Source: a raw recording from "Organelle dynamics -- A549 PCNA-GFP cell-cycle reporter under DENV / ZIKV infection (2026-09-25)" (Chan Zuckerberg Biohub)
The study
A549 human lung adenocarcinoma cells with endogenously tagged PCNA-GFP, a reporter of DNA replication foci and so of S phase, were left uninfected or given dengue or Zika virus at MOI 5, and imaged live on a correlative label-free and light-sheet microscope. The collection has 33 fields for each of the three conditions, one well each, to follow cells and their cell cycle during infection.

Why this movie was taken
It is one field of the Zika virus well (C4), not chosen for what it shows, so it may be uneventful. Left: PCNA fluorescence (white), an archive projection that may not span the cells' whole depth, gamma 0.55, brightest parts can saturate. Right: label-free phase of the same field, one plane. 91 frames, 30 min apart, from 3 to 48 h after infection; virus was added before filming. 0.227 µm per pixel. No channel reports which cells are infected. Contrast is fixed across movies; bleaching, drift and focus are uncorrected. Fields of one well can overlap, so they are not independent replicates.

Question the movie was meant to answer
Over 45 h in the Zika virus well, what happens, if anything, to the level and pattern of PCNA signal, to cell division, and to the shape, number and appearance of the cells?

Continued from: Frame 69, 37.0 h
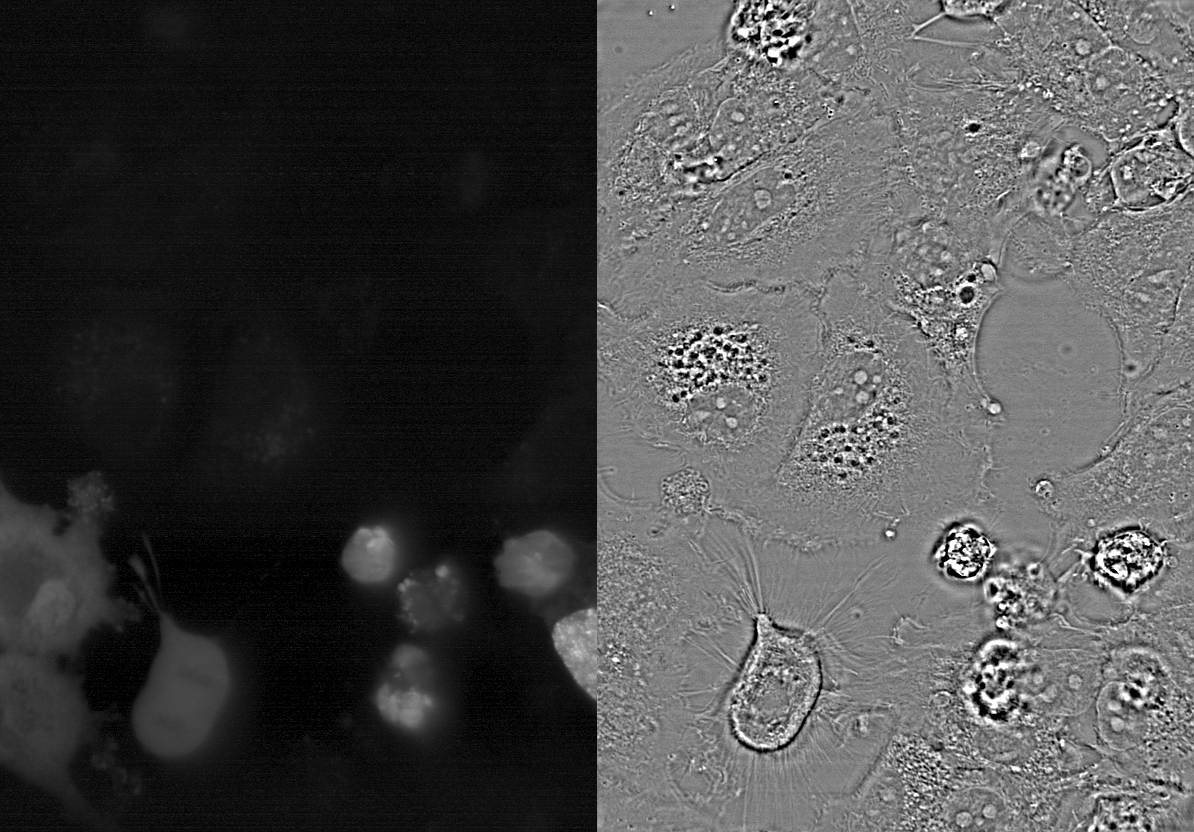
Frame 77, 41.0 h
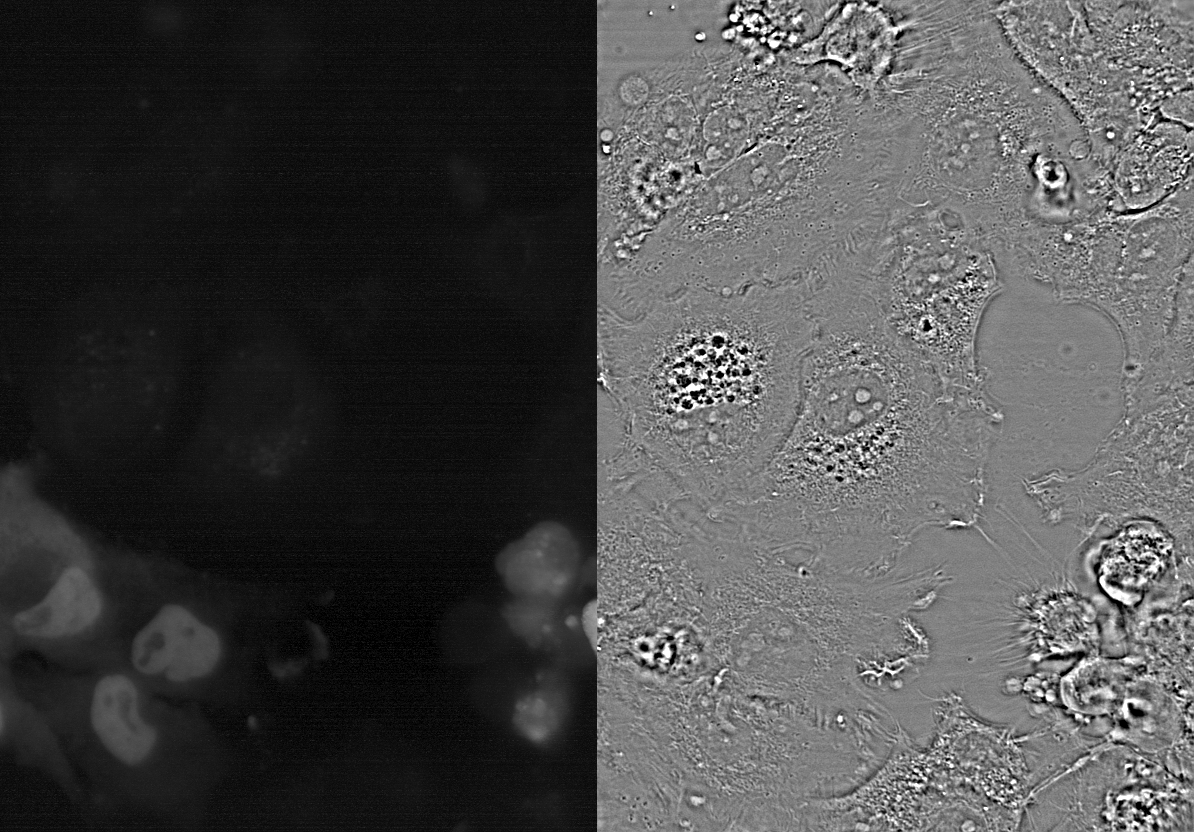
The second G2 cell has divided: after its two chromosome bands at 37 h, two spread daughters with separate nuclei lay in its place by 37.5 h. Respreading was faster than in the earlier divisions, and cytokinesis itself fell between frames. With the earlier daughters this makes four labelled nuclei, all probably in G1. The newer pair already held PCNA above the cytoplasmic level at 37.5 h, and all four are now even around nucleolar gaps, with no replication foci. The upper older daughter's nucleus has been pressed into a crescent at the edge of its rounded PCNA-dim area, while the newer nuclei are notched or lobed. Unlike the first pair, the older daughters are still spread about 5 h after division. A dense vesicle cluster appeared among these cells by 40.5 h; its owner is unclear.

A PCNA-dim cell rounded among the apoptotic remnants by 40.5 h and is now two blebbing bodies, probably daughters. Its contraction seems to have dragged the remnants along, which remain uncleared.

The right-edge cell kept its foci through 39.5 h, but too little is now visible to judge its phase. The left droplet-laden cell has packed its droplets more tightly without collapsing, while the cell beside the gap has lost its largest vesicles or blebs. Another upper-edge cell has contracted, fate open.

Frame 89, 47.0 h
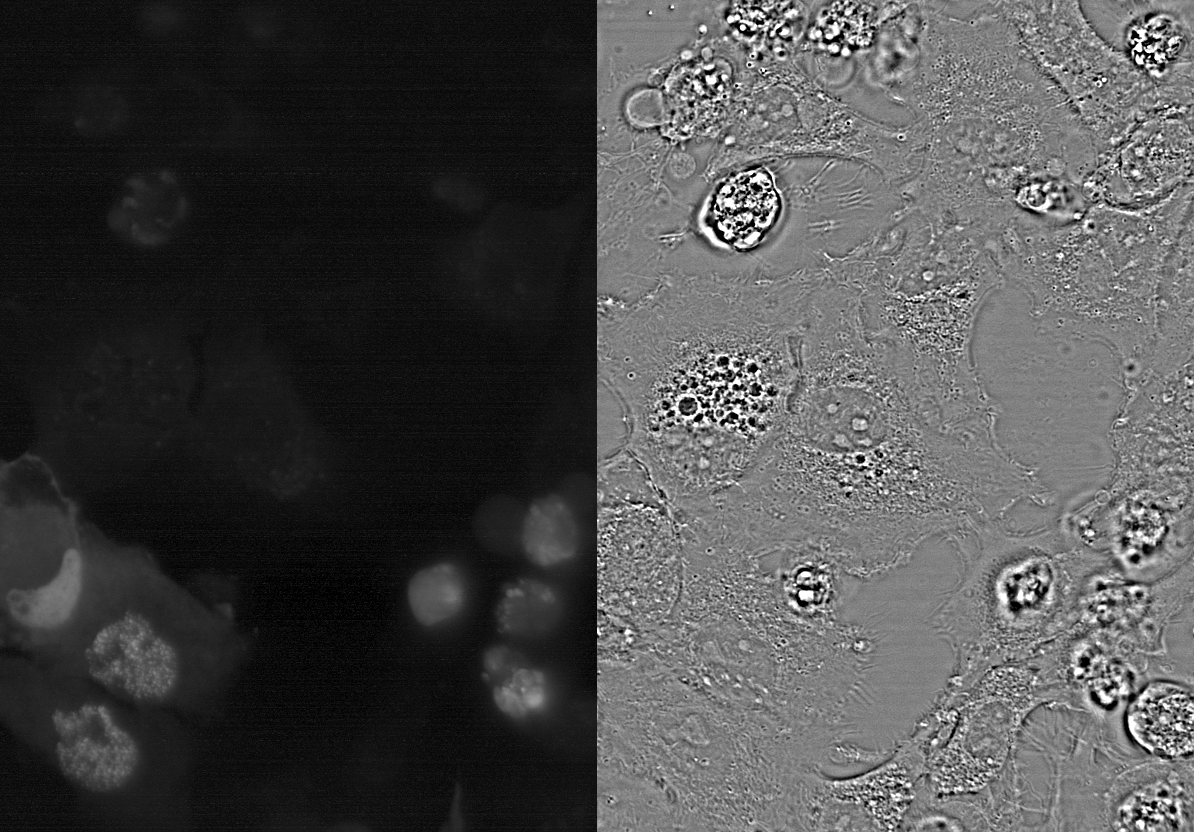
Both daughters of the second G2 cell have entered S phase, about 9–10 h after their mother's anaphase at 37 h. Their PCNA was still even at 46 h; fine foci filled the lower nucleus by 46.5 h and the upper by 47 h, as expected when clamps load at many origins. These neighbouring sisters stayed in view since division, and their near-synchrony suggests a shared G1 clock. Sister pairs in an uninfected field needed a similar 9–10 h, so G1 was not visibly prolonged. The labelled cell above them, from the other division, has no foci at about 11 h. Its crescent nucleus curves around the large, rounded, PCNA-dim area present since it divided. In Zika-infected A549 cells, replication membranes cluster on one side of the nucleus inside a vimentin cage (PMC13288479). That could explain this shape, but a vacuole could too.

Death continues alongside. An upper-left cell, spread at 41 h, blebbed by 42 h, became spiky, then compacted with dim PCNA in peripheral patches, probably apoptosis. A neighbour contracted by 46 h and has ballooned; the upper-edge cell is now a ballooned mass, favouring death. Two right-edge balls remain unresolved.

The vesicle cluster has travelled across the cells, so it is probably debris. The left droplet-laden cell has gained a larger vacuole but stays spread.

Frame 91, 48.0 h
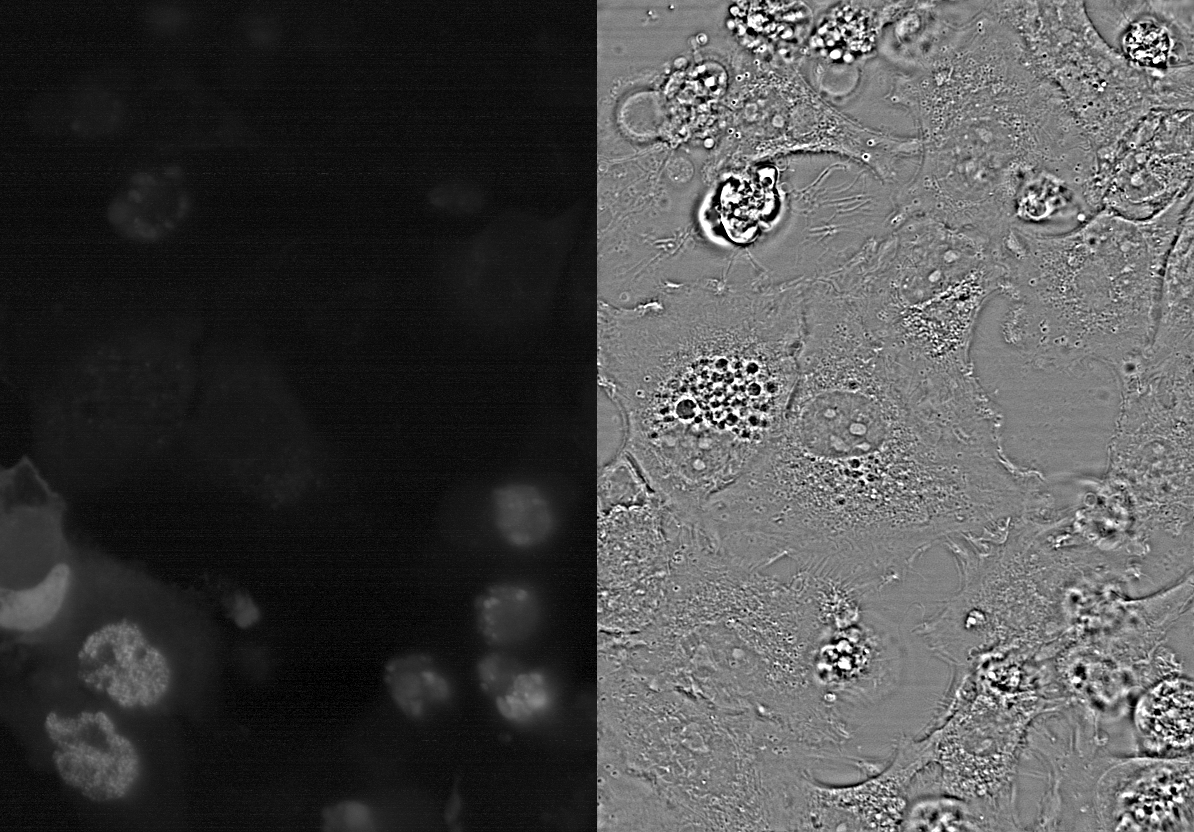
Replication and death are still running side by side at the end. The two sister nuclei keep fine PCNA foci around clear nucleolar gaps, so origin firing has been followed by at least an hour of sustained synthesis. The cell above them still has no foci, and its crescent nucleus still curves around the PCNA-dim area.

One remnant beside the apoptotic group, once a labelled daughter of the first division or a cell that died beside it, shifted by about 19 µm within 30 min, and its nearly even PCNA became dimmer and patchy. Further breakdown is likely, although rotation or defocus could contribute. The upper-left dying cell has become more irregular and refractile, and the neighbour's balloon is slightly larger and fainter, consistent with osmotic swelling. The right-edge balls have not respread, and the droplet-laden cell remains attached.

Over 45 h, cells here completed S phases and divided, but several died, including both daughters of one division. Three uninfected fields of the same experiment instead grew denser and kept few such remnants, so the deaths probably reflect infection at least in part. Without an infection marker, no individual death can be credited to Zika.

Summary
PCNA, the sliding clamp of DNA replication, gathers into foci in S phase and spreads through the nucleoplasm in G1 and G2. These A549 cells cycled out of step. Four labelled cells divided: one by 12 h after a G2 of about 1.5 h, one by 23.5 h after replicating from about 4 to 18 h, and two by 36 h and 37.5 h after replicating from about 15 to 31.5–32 h. Both daughters of the last division entered S at 46.5–47 h, after a G1 of about 9–10 h. PCNA-dark cells also divided, some blebbing for hours as they respread.

Death ran alongside. One cell became apoptotic at 14 h as its foci disappeared, and another at 25 h without having visibly replicated. Both daughters of the second division (23.5 h) collapsed at 31.5–32 h. From about 30 h several PCNA-dark cells also contracted, blebbed or ballooned, and many remnants stayed uncleared. Droplet-laden cells persisted without collapse.

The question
PCNA kept switching between even and focal patterns: foci at 3, 16.5, 27 and 48 h, and even G2 signal at 34.5 h. There was no general arrest, and division continued (12, 23.5, 36 and 37.5 h). Overall PCNA level cannot be judged, because bleaching and focus are uncorrected and labelled cells moved or died. Rounded, compact or ballooned cells were absent or rare at 3 h and common at 34.5 and 48 h. The coarse, strongly contrasted area that includes them rose from about 4% to 12% of the phase field; it reached 11–12% in two other Zika fields but 5–6% in three uninfected fields, which grew denser with few remnants. Cell number was not measured. The excess death therefore probably reflects infection, but there is one well per condition and no infection marker, so neither single deaths nor continued cycling can be assigned to virus.

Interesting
1. S phase lasted about 14, 16 and 17 h in three cells here, against about 11–15 h for four nuclei in one uninfected field, while G1 was about 9–10 h in both. Any slowing is therefore small, and partly belongs to the line or the imaging. The durations are secure, the difference is not. Measure S-phase length in all fields of each well, with DNA fibres for fork speed.

2. Both daughters of the 23.5 h division died within about 30 min of each other, 8–9 h after mitosis, while both sisters of the 37.5 h division entered S together. Dying sisters may have inherited damage or virus from their mother; the small nuclear lobe hints at mis-segregation, although lobed nuclei also appear in uninfected fields. The paired death is clear, but it is one family. Track many sister pairs with caspase, DNA-damage and infection reporters.

3. A rounded PCNA-dim area, roughly 15–20 µm across in the clearest case, lay beside the nucleus as daughters left mitosis in two families (24.5 and 37 h) and bent one nucleus in each into a crescent; one lasted to 48 h. Daughters of three uninfected divisions examined showed none. Zika replication membranes cluster on one side of the nucleus in A549 cells (PMC13288479) and form a large ER-derived compartment there in other cells (PMC13517270), so this may be a visible trace of infection; a vacuole is the main alternative. Confidence is moderate for the structure, low for its identity. Stain for dsRNA, NS3 and ER, image in 3D, and count such nuclei in all three conditions.

